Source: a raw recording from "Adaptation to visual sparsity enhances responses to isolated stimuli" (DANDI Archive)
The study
The authors image genetically targeted neurons of the motion-vision pathways in the optic lobe of living, head-fixed Drosophila viewing light and dark patterns, and ask how ON (brightening) and OFF (darkening) pathways adapt to stimulus sparsity, that is, whether contrast changes are rare and isolated or dense.

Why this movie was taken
It is one of many recordings made to measure visual responses by cell type; nobody chose it for what it shows, and it may be uneventful. Mi1 neurons (ON-pathway medulla cells) express GCaMP6f (brighter = more calcium; genotype given as +;UASGC6f;R19F01) in a female 2-7 days old. One optical plane. Top: fluorescence. Bottom: difference from each pixel's median in this clip (grey none, white brighter, black dimmer). The clip is one minute, starting 5.7 min into a 10 min recording: 168 frames, each averaging 3 raw frames, about 0.36 s apart (rate inferred, so times are approximate). Stimulus identity and times are not recorded; scale unknown; orientation may be rotated or mirrored. Background was subtracted and the images smoothed; averaging limits fast events. Speckle is photon noise, paired black and white edges may be tissue motion, and faint stripes stray stimulus light. Motion and bleaching were not corrected by the preparers.

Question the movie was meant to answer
Does calcium in Mi1 neurons change during visual stimulation, and if so where, when and in which direction?

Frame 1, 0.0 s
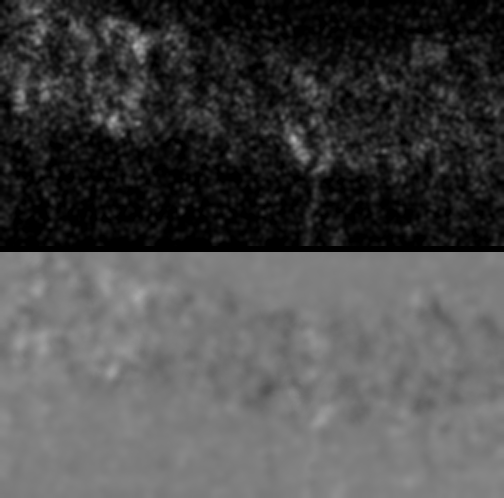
Mi1 neurons relay brightening through the fly's medulla, roughly one cell per visual column, so neighbouring cells sample neighbouring points in space. From other work, photoreceptors drive L1, whose glutamate inhibits Mi1; light hyperpolarizes L1 and Mi1 depolarizes. This sign inversion needs the glutamate-gated chloride channel GluClα in the circuit but survives its loss from Mi1 alone, and GABA acting through Rdl contributes (PMC6845231). Calcium then enters, and Mi1 releases acetylcholine onto the dendrites of T4, the first direction-selective ON cells. Each Mi1 sends a neurite down its column with arbors in several layers, mainly M1, M5 and M9/10. GCaMP6f reports calcium there, though resting brightness also depends on indicator expression and on how much arbor crosses the plane.

Here the labelled arbors form a patchy band of neuropil, probably one medulla layer or adjoining ones, and a thin process leaving it near mid-band is probably a Mi1 neurite running between layers. None is seen leaving the far edge, which would suit terminal arbors in M9/10, but orientation is unrecorded. Calcium averages nearly a fifth below its median for this minute; only some arbors toward one end and the mid-band neurite sit above theirs. Most columns are therefore probably near rest, although one noisy frame cannot show it.

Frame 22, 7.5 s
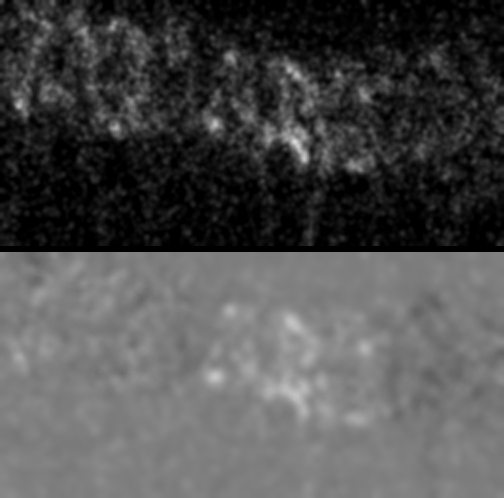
A few Mi1 cells near mid-band have responded twice with clear calcium rises, while most of their neighbours stayed low. Calcium was low across the band until about 4.3 s. At 4.6 s two adjacent mid-band arbors and the neurite leaving the band brightened together, nearly doubling their usual level in the strongest arbor, and a weaker column-like strip nearer one end joined at 5.0 s. Arbor and neurite rising together, with no matching dark edge, argues against tissue motion and supports the process being a Mi1 neurite whose cell depolarized along its length.

The strongest arbor and its neurite had dropped to about half that rise by 6.0 s, then climbed back to a second peak at 6.7 s as smaller arbors between the two sites rose. By 7.5 s both have fallen, and weaker calcium occupies a wider group of mid-band arbors. GCaMP6f usually decays within about a second, so two peaks about 1.5 s apart mean the cell was driven again, not that one calcium load lingered. This changing set of columns fits local brightening reaching different points in space, but without stimulus times spontaneous activity remains possible.

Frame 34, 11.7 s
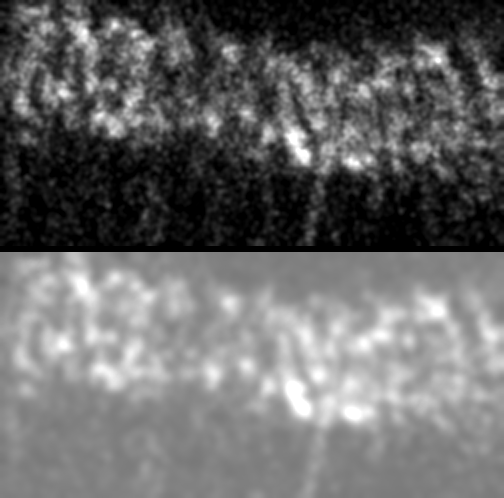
Mi1 cells across the whole imaged band now carry raised calcium together, unlike the patchy responses before. The earlier mid-band response had faded by 8.5-8.9 s, when its strongest arbor dipped below its median, perhaps a dark phase lowering tonic calcium. That arbor and its neurite then responded again at 9.2 s, briefly and clearly, with neighbouring columns weakly raised at 9.6 s; the neurite was back near its usual level by 10 s.

The shared rise began elsewhere. At 10.6 s one column between mid-band and the end, with its own neurite, brightened while most of the band was little changed. By 11.0 s mid-band arbors, their neighbours and the mid-band neurite had risen strongly, and by 11.7 s arbors along the entire band had joined, taking the band to nearly two and a half times its usual level. The same arbors brighten in place without dark partners, and the tissue outside the band barely changes, which argues against movement or stray light.

Because each Mi1 views a small patch of space, this shared rise probably reflects brightening over a wide area that reached some columns a few tenths of a second before others. A change in brain state could also contribute; without stimulus times, neither is proven.

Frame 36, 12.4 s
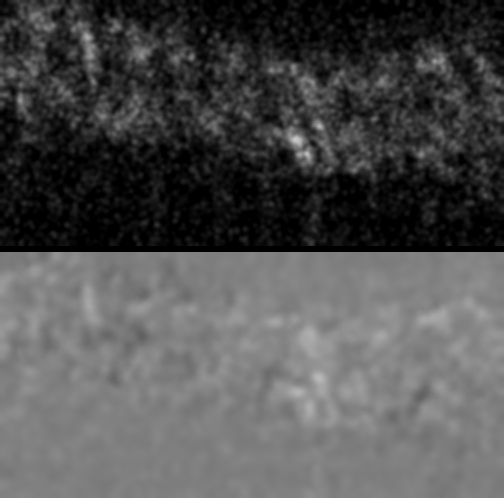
Mi1 cells across the band have cleared their shared calcium rise almost as quickly as it appeared, so the drive was brief. At 12.1 s most columns had lost roughly a third of their signal, while the strongest mid-band arbor, its neighbours and the neurite stayed clearly raised, along with one site toward an end of the band. By 12.4 s nearly all columns are close to their median and the neurite has almost faded, leaving only a weak mid-band residue.

A fall this fast is near what GCaMP6f can follow, since its signal falls at about 1-5 per second (PMC5138832), so calcium entry probably stopped around 11.7-12.1 s, with pumps and buffers removing the rest. Returning darkness could do this, as L1 resumes glutamate release and inhibits Mi1. A transient response to lasting light is less likely, because in other flies Mi1 calcium decays only to a plateau while a full-field flash stays on (PMC6845231, PMC13211874). The mid-band lag may only reflect a larger peak. No dip below the median has appeared by this point.

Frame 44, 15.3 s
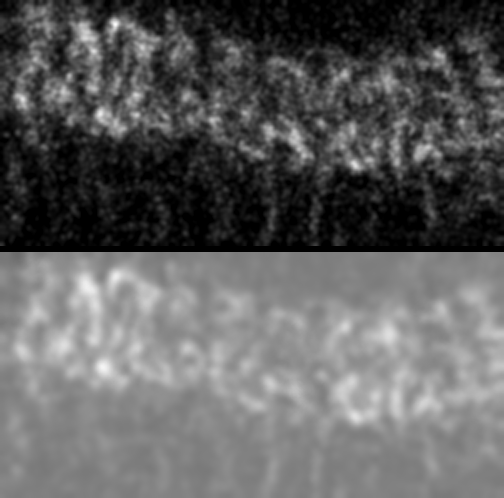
Mi1 cells have fired a second band-wide calcium rise, this time after a local response in different columns. Calcium kept falling to 13.8 s, when most columns lay slightly below their medians, but only back to about the level held before the first responses, so the band as a whole shows rest and not an undershoot. The strongest mid-band arbor is the exception: at less than half its median by 13.8 s, it lay well below its own early level.

By 14.2 s one small group of columns, between mid-band and the end opposite the earlier strip, had risen sharply at both edges of the band and along a neurite. This fits whole cells depolarizing, while mid-band stayed low. By 14.9 s that group was fading and mid-band arbors and neurites were recovering; by 15.3 s nearly every column is raised, with several spaced neurites visible.

Local then shared activation, starting in new columns, fits brightening that moves or varies in space, followed by wide brightening, though stimulus timing is unknown. The mid-band dip may be dark-driven inhibition: exciting L1 in other flies does lower Mi1 calcium below rest (PMC6079023). Return to rest in a frequently active arbor could look similar.

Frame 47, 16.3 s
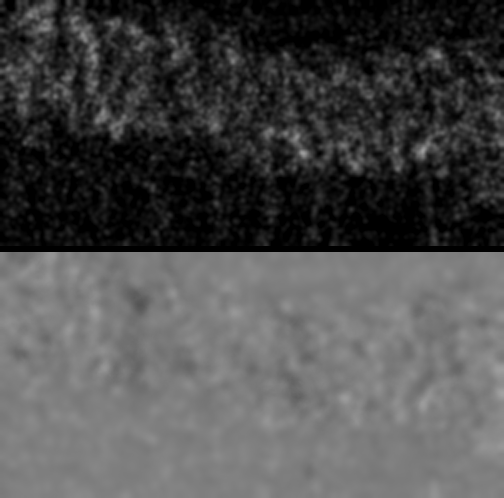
Mi1 cells have completed a second brief shared response: calcium climbed further until about 15.6 s, then cleared across nearly the whole band within roughly 0.7 s. At the peak, the largest rises were in columns toward one end and in a group on the other side of mid-band, with the centre between them weaker. By 16.0 s most arbors and the neurites had dropped sharply, leaving a modest residue mainly in the end columns, and by 16.3 s these too are near their median.

The quick collapse again suggests that depolarizing drive stopped soon after the peak, whether through returning darkness or a transient response to lasting light. The uneven peak means the shared drive did not affect all columns equally. Spatially varied brightening could do that, as could differences in expression or in arbor crossing the plane. Small patches now sit slightly below median, but they are too weak and scattered to show band-wide inhibition.

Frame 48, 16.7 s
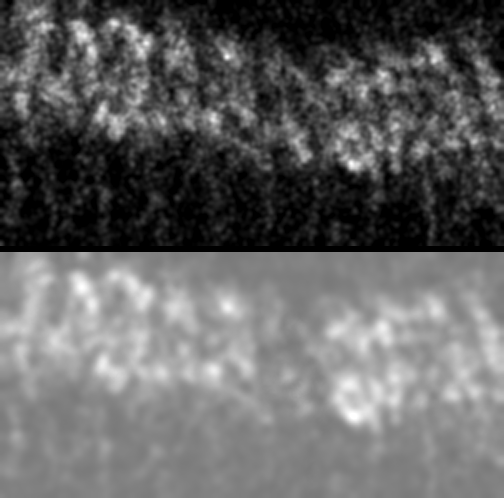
Mi1 cells across most of the band have launched a third shared calcium rise, within one frame and only about a second after the second one peaked. Arbors along both edges of the band brighten in place, without dark partners, and several neurites outside it rise too, so whole cells were probably depolarized again. No local response came first this time, though one could hide within the 0.36 s step.

Such a strong return shows that these cells were not left unresponsive by the previous event. Renewed brightening after a brief dark phase would explain the fall and rise, but the stimulus remains unknown.

A central group of columns rises by only about a third while most others double or triple, as it was weaker at the last peak. Mid-band arbors rose strongly near 11 s, so if these are the same columns, low expression or little arbor in the plane cannot be the main reason. Weaker local brightening, surround inhibition or adaptation from recent activity could each produce this gap.

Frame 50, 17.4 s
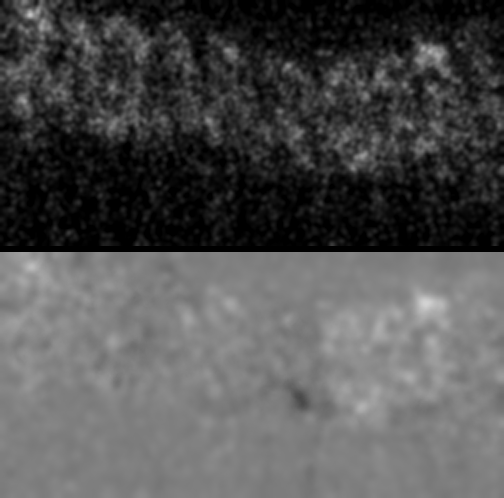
Mi1 cells have cleared most of their third shared calcium rise within about 0.7 s, like the second, so each bout of drive seems to have been brief. The fall started later in the end columns: at 17.0 s the band as a whole still held about two thirds of its signal and the neurites were fading, while columns at one end were as high as before or higher, so calcium was probably still entering there. By 17.4 s those end columns have fallen too, keeping a modest residue at the far edge, the one away from the neurites. The group beyond mid-band also stays modestly raised, with one far-edge arbor there still about double its usual level. Calcium may still be entering that arbor, or its cell may be receiving fresh local drive.

In the central gap, one arbor at the neurite edge now lies below its median and its neurite is dim too, with no bright partner to suggest movement. At 16.7 s it was visibly fluorescent yet rose only modestly, so missing indicator does not explain its weak response. Dark-driven inhibition could produce this dip, but so could a return to rest in a frequently active arbor.

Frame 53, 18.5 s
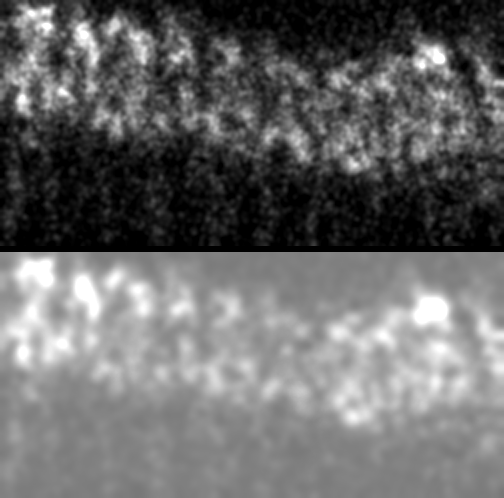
Mi1 cells have produced a fourth shared calcium rise, this time preceded by a strongly local response. By 17.8 s the far-edge arbor that had stayed raised brightened to nearly four times its usual level, together with a narrow strip running across the band toward the neurite edge, while most other columns sat at or slightly below their medians. This supports fresh local drive, not slow clearance. The arbor and strip probably belong to one Mi1 cell or a few neighbours, depolarized through much of their column depth. The band may therefore span more than one arbor layer, M9 and M10 for example.

At 18.1 s that arbor was still high, with weak rises elsewhere; by 18.5 s arbors along the whole band had risen, most strongly in the leading column, the group between it and mid-band, and the end columns. Local brightening followed by wider brightening would fit, but stimulus timing is unknown.

The central columns now join more weakly, and their dipped arbor has recovered above its median, so any inhibition there was reversible within about a second.

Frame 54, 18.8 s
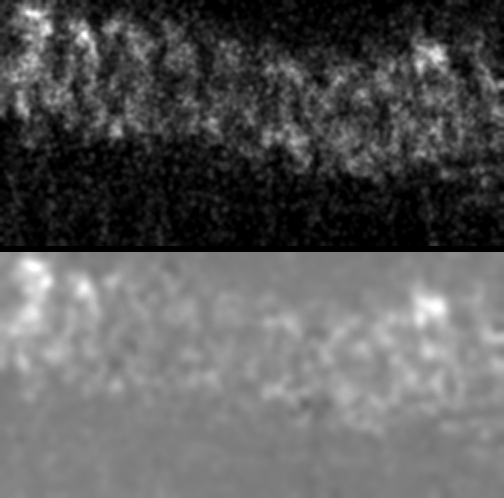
Mi1 cells are already clearing their fourth shared calcium rise one frame after it was seen, so strong calcium entry has probably stopped in most columns. The fall is uneven. Several far-edge arbors just inward from the end columns have lost about 70% of their rise, whereas the end columns and the arbor that led this event have lost only about a third. Passive decay from a larger peak would leave more signal but take the same fraction, so these columns probably stayed depolarized longer, perhaps because their points in space darkened later. Differences in calcium handling between arbors could contribute. No column is fully back to its median yet.

Central columns keep a weak elevation, and a small patch at the neurite edge there dips slightly below its median, too faint to establish inhibition.

The four shared peaks, near 11.7, 15.6, 16.7 and 18.5 s, are irregularly spaced. That would suit an irregular light sequence better than a steady flicker, though spontaneous activity is not excluded.

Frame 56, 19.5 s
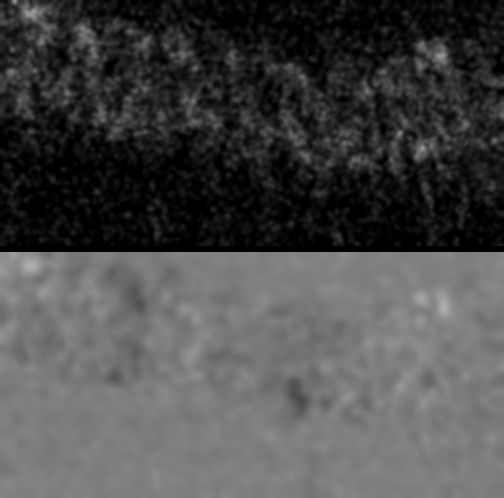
Mi1 cells have finished clearing their fourth shared calcium rise, and the band is back at its quiet level. By 19.2 s most columns were near their medians; by 19.5 s the band averages about 17% below, matching the quiet spells before these bouts, so this shared lowering is rest and not an undershoot. The end columns and the far-edge arbor that led the event declined more gradually, keeping a small residue at 19.5 s. Ordinary GCaMP6f decay from the largest peaks could explain this final tail without continued drive.

Two places are lower than the rest. The faint dip of 18.8 s has become clear in a mid-band arbor at the neurite edge, now about half its median with its neurite dim too. By 19.5 s a weaker set of low patches also spans much of the band's depth nearer the end columns, perhaps one Mi1 column losing calcium along its length. Neither has an equally strong bright partner, although a slight tissue shift could contribute. Renewed L1 inhibition in darkness could lower tonic calcium here, but return to rest in frequently active arbors would look the same.

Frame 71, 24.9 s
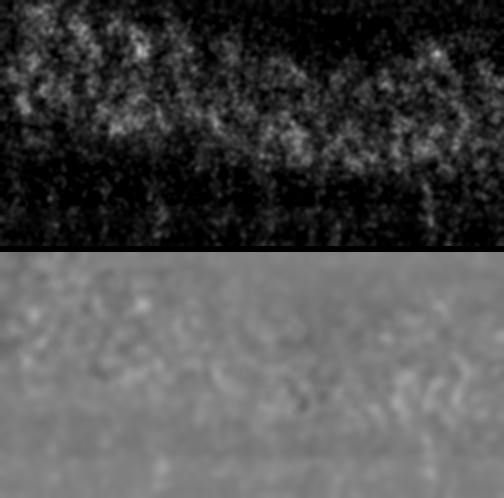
Mi1 cells have spent this interval mostly at their quiet level, with one strong local response and no band-wide rise. At 22.0 s a few end columns brightened strongly at both band edges, with a raised strip joining one arbor at the neurite edge to one at the far edge. This probably shows one or two neighbouring Mi1 cells depolarized along their columns, and strengthens the idea that the band spans more than one arbor layer. By 23.1 s they had nearly cleared, so the drive was brief. Local brightening confined to their points in space would fit.

The mid-band dip weakened around 21.3-22.0 s, then returned by 22.4 s. At 23.4 s it was part of something wider: nearly all columns were below their medians together, the band averaging about 30% down, and by 24.5 s it had recovered. A coordinated fall and recovery within about a second could be a dark phase inhibiting many Mi1 cells at once, though a small movement of the tissue around then may contribute.

By 24.9 s the mid-band dip has mostly recovered, while scattered arbors and two neurites are slightly raised. This may be weak shared activation, but is too faint to be sure.

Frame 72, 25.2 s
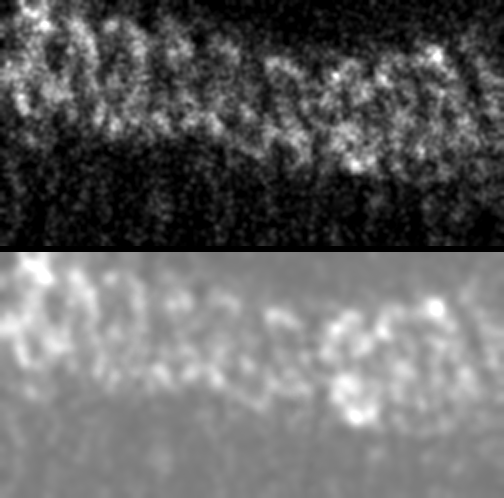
Mi1 cells have fired a fifth shared calcium rise, going from near their median to strongly raised across the band within one frame, about 0.36 s. Relative to their usual level, a group beyond mid-band gains most, more than tripling in one or two columns that brighten at both edges; the end columns nearly triple and show the largest signal beside it. Central columns join more weakly, and the mid-band arbor that kept dipping is now above its median, so its low-calcium state did not prevent recruitment.

The response outlines arched, partly hollow arbors. These probably wrap column centres occupied by unlabelled processes, such as the axons of other columnar neurons. Arbors rise in place and tissue outside stays flat, which argues against movement or stray light.

The faint activity at 24.9 s was not clearly an early phase: its brightest neurite has faded somewhat, and most of its arbors are not those now strongest. Sudden wide brightening after several quieter seconds fits, with differing local contrast, but stimulus timing remains unknown.

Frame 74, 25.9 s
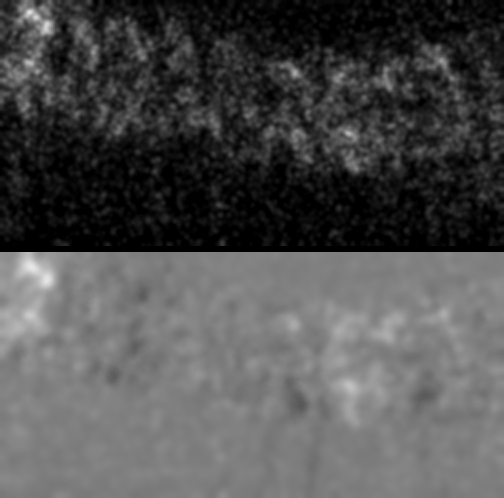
Mi1 cells have cleared most of their fifth shared calcium rise within about 0.7 s, but some columns held theirs longer. By 25.6 s most columns kept only about half their rise and the neurites had fallen sharply, while the far-edge arbor at the end climbed slightly further, with raised calcium deeper in the same columns. A large peak decaying passively should already have dropped, so calcium probably kept entering there, as if those points in space stayed bright longer or brightened again. One column just beyond mid-band also declined slowly at both edges, which fits a whole cell recovering late. By 25.9 s all of these are falling too.

The mid-band arbor at the neurite edge is below its median again, with its neurite dim, as are another arbor beyond mid-band and a faint chain nearer the end columns, probably the one seen at 19.5 s. Low calcium recurring soon after shared peaks would suit inhibition in returning darkness, but rest in frequently active arbors remains possible.

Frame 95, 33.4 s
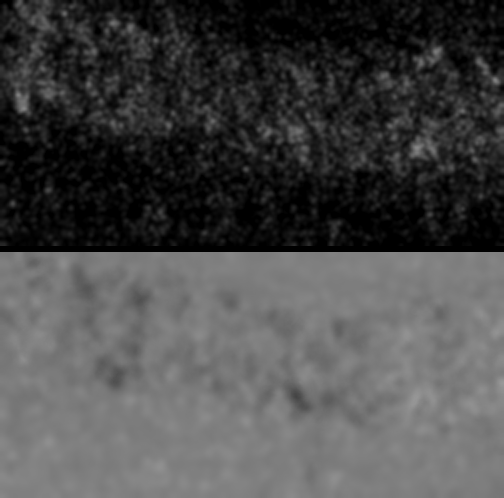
Mi1 cells have settled into the quietest state so far, low across the whole band, with no band-wide rise. The end columns lost nearly all their raised calcium by 26.6-27.0 s, so their prolonged drive had stopped. From then on every column lies below its median, the band averaging about a quarter under it, and from 28.8 to 31 s it is lower than in any earlier quiet spell. Such a shared low could mean a long stretch without brightening, lowered tonic drive from brain state, or a slight change of focus.

Within it, two places stand out. The chain nearer the end columns stays low through 33.4 s, probably one or more Mi1 columns without their usual activity. The mid-band arbor at the neurite edge behaves differently: it is near its median at 28.4 s, down by about half at 28.8-31.2 s, back at its median with its neurite visible at 32.0 s, and low again now. At 32.0 s it was among the brightest arbors yet only at its median, so its usual calcium signal is high and the dips probably mark loss of that tonic activity. Darkness, through L1 inhibition, could cause this, but so could reduced excitation.

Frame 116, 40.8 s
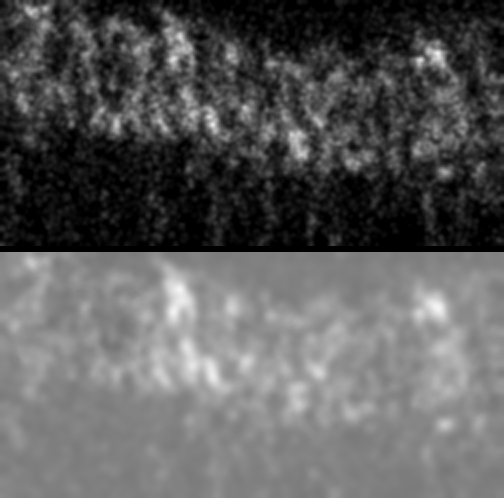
Mi1 cells have fired a sixth shared calcium rise after several quiet seconds, and this time different columns lead. It built over two frames from 40.5 s and is smaller than most earlier ones, about 70% above the band's usual level. The strongest calcium lies between the end columns and mid-band, in arbors running between both band edges, with another strong far-edge arbor beyond mid-band. The end columns, which nearly tripled at 25.2 s, rise only modestly. Column ranking is therefore not fixed by expression or optical plane, and probably follows local contrast or recent activity.

Before this came a few local responses. At 34.8 s a narrow mid-band group brightened at both edges and along a neurite, then cleared by 35.9 s, while the arbor beside it stayed low; neighbouring columns can hold opposite states, as expected if each follows its own point in space. At 37.3-39.4 s the end columns brightened, and mid-band briefly at 38.7 s.

Meanwhile the whole band climbed slowly from its deep low, to only a few per cent below median by 39 s, so tonic calcium was already recovering. Several neurites are visible at the peak, supporting whole-cell depolarization.

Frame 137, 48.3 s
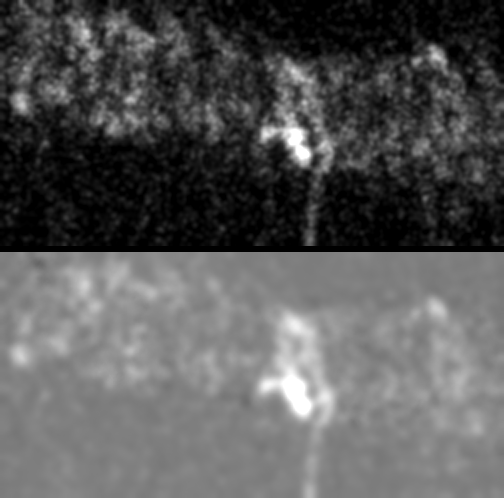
A mid-band Mi1 cell, or two neighbours, is now strongly depolarized through the depth of its column. Calcium fills a large arbor at the neurite edge, two strands running to a smaller far-edge arbor, and the neurite leaving the band. The large arbor is the one that kept dipping, so its low state was reversible. Its rise built from about 47.6 s.

The sixth shared rise had largely cleared by 41.9 s, but the band did not return to its quiet level. Between bouts it now sits about half again as high as at 27-36 s, most near mid-band and least beyond it and toward the end. Tonic calcium has therefore probably risen, through brighter or denser stimulation or arousal; a change of focus is not excluded.

Local responses rode on this level: at 43.3 s near mid-band and farther beyond it, at 44.7 s toward the end columns, a strong one at 46.1-46.5 s from mid-band to beyond it, and at 47.2-47.6 s toward the end. This handover among columns fits brightening at changing points in space. Adjacent columns now share a modest rise, so wider drive accompanies this cell's peak, but spontaneous activity is not excluded.

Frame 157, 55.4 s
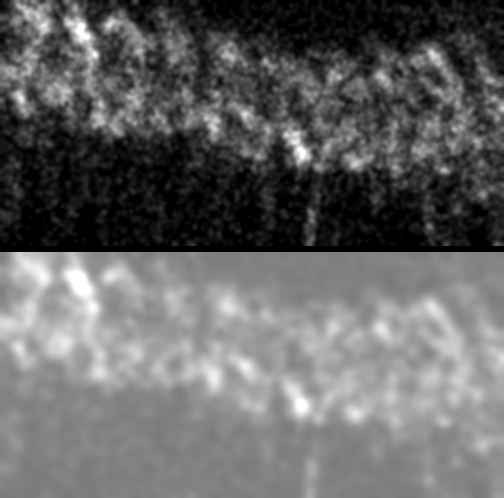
Mi1 cells have produced a seventh clear shared calcium rise, this time drawing in the central columns that stayed weak in several earlier ones. Arbors brighten in place along both edges and through the band's depth, strongest in columns at one end. Neurites more than double as a group, so whole cells were probably depolarized, as wide brightening would do.

The mid-band cell lost its neurite signal by 49.3 s and its main arbor was back to its median by 50.1 s, then both rose again at 50.8 s, so it was driven afresh. At 51.8-52.2 s neighbouring columns beyond it doubled. At 52.9 s its arbor lay below its median while an adjacent arbor and that cell's neurite were raised.

A broad but incomplete rise followed. At 53.6 s columns nearer the end led, outlining arched arbors; at 54.0 s the mid-band arbor and neurite peaked with much of the band, which matched the sixth rise in average size, while columns well beyond mid-band barely changed. It had mostly faded by 54.7 s.

The mid-band arbor's swing from below median to more than double within about 1.1 s supports active, reversible control of each column, perhaps by darkness and light at its point in space, though spontaneous activity remains possible.

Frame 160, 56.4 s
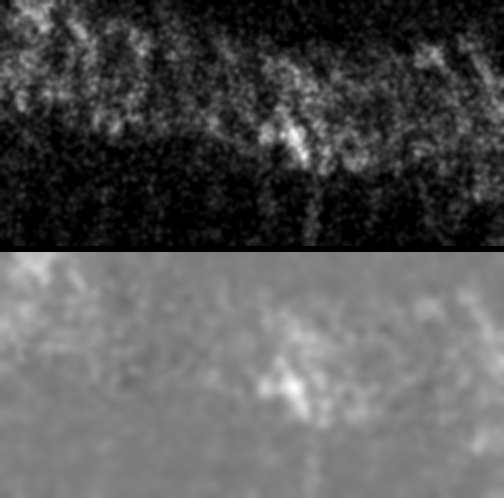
Mi1 cells have cleared most of their seventh shared calcium rise, but mid-band cells were driven longer than the rest. Calcium stayed high or climbed further until 55.7 s, strongest in the end columns, then fell by about 40% across the band by 56.1 s. Over that same step the mid-band arbor at the neurite edge and a second lobe beside it held their signal, and a far-edge arbor facing them stayed as bright, as in the column filled at 48.3 s. The end columns had comparably large peaks yet lost a third or more, so slow decay from a big peak cannot explain this; calcium probably kept entering one mid-band cell or two neighbours.

By 56.4 s the second lobe and the far-edge arbor have halved, yet the main arbor remains near twice its median and its neurite is strongly raised again. One cell therefore seems to stay depolarized while its neighbour recovers. One far-edge arbor at the end is still clearly raised, with most other columns near their usual level. Wide brightening ending while those points in space stayed bright would fit, though intrinsic activity remains possible. Faint low patches between the end columns and mid-band are too weak to establish inhibition.

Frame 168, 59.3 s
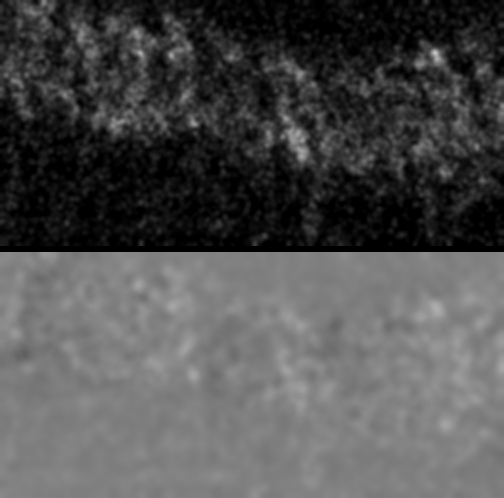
Mi1 cells have passed activity among separate columns without another strong band-wide rise, and calcium is now close to median nearly everywhere. At 56.8 s the mid-band arbor and its neurite were still strongly raised, as was an end column. By 57.5 s that arbor had dropped sharply, while a second, parallel neurite and a group nearer the end rose. This handover shows at least two mid-band Mi1 cells with different timing.

Weak activity at 57.9 s was widespread but strongest toward the end columns. At 58.2 s the neighbouring mid-band arbor peaked with a far-edge arbor, then both cleared by 58.9 s as a column beyond mid-band brightened through its depth.

The median is not rest here: the band's level after 57 s stays above that of its quiet spells in the first 40 s, so tonic calcium remained raised. Brightening at changing points in space fits the sequence. Over the minute, Mi1 calcium clearly rose, locally, in shared bouts and in its level between them, with smaller reversible dips; without stimulus times, visual drive remains probable rather than proven, and inhibition in darkness unconfirmed.

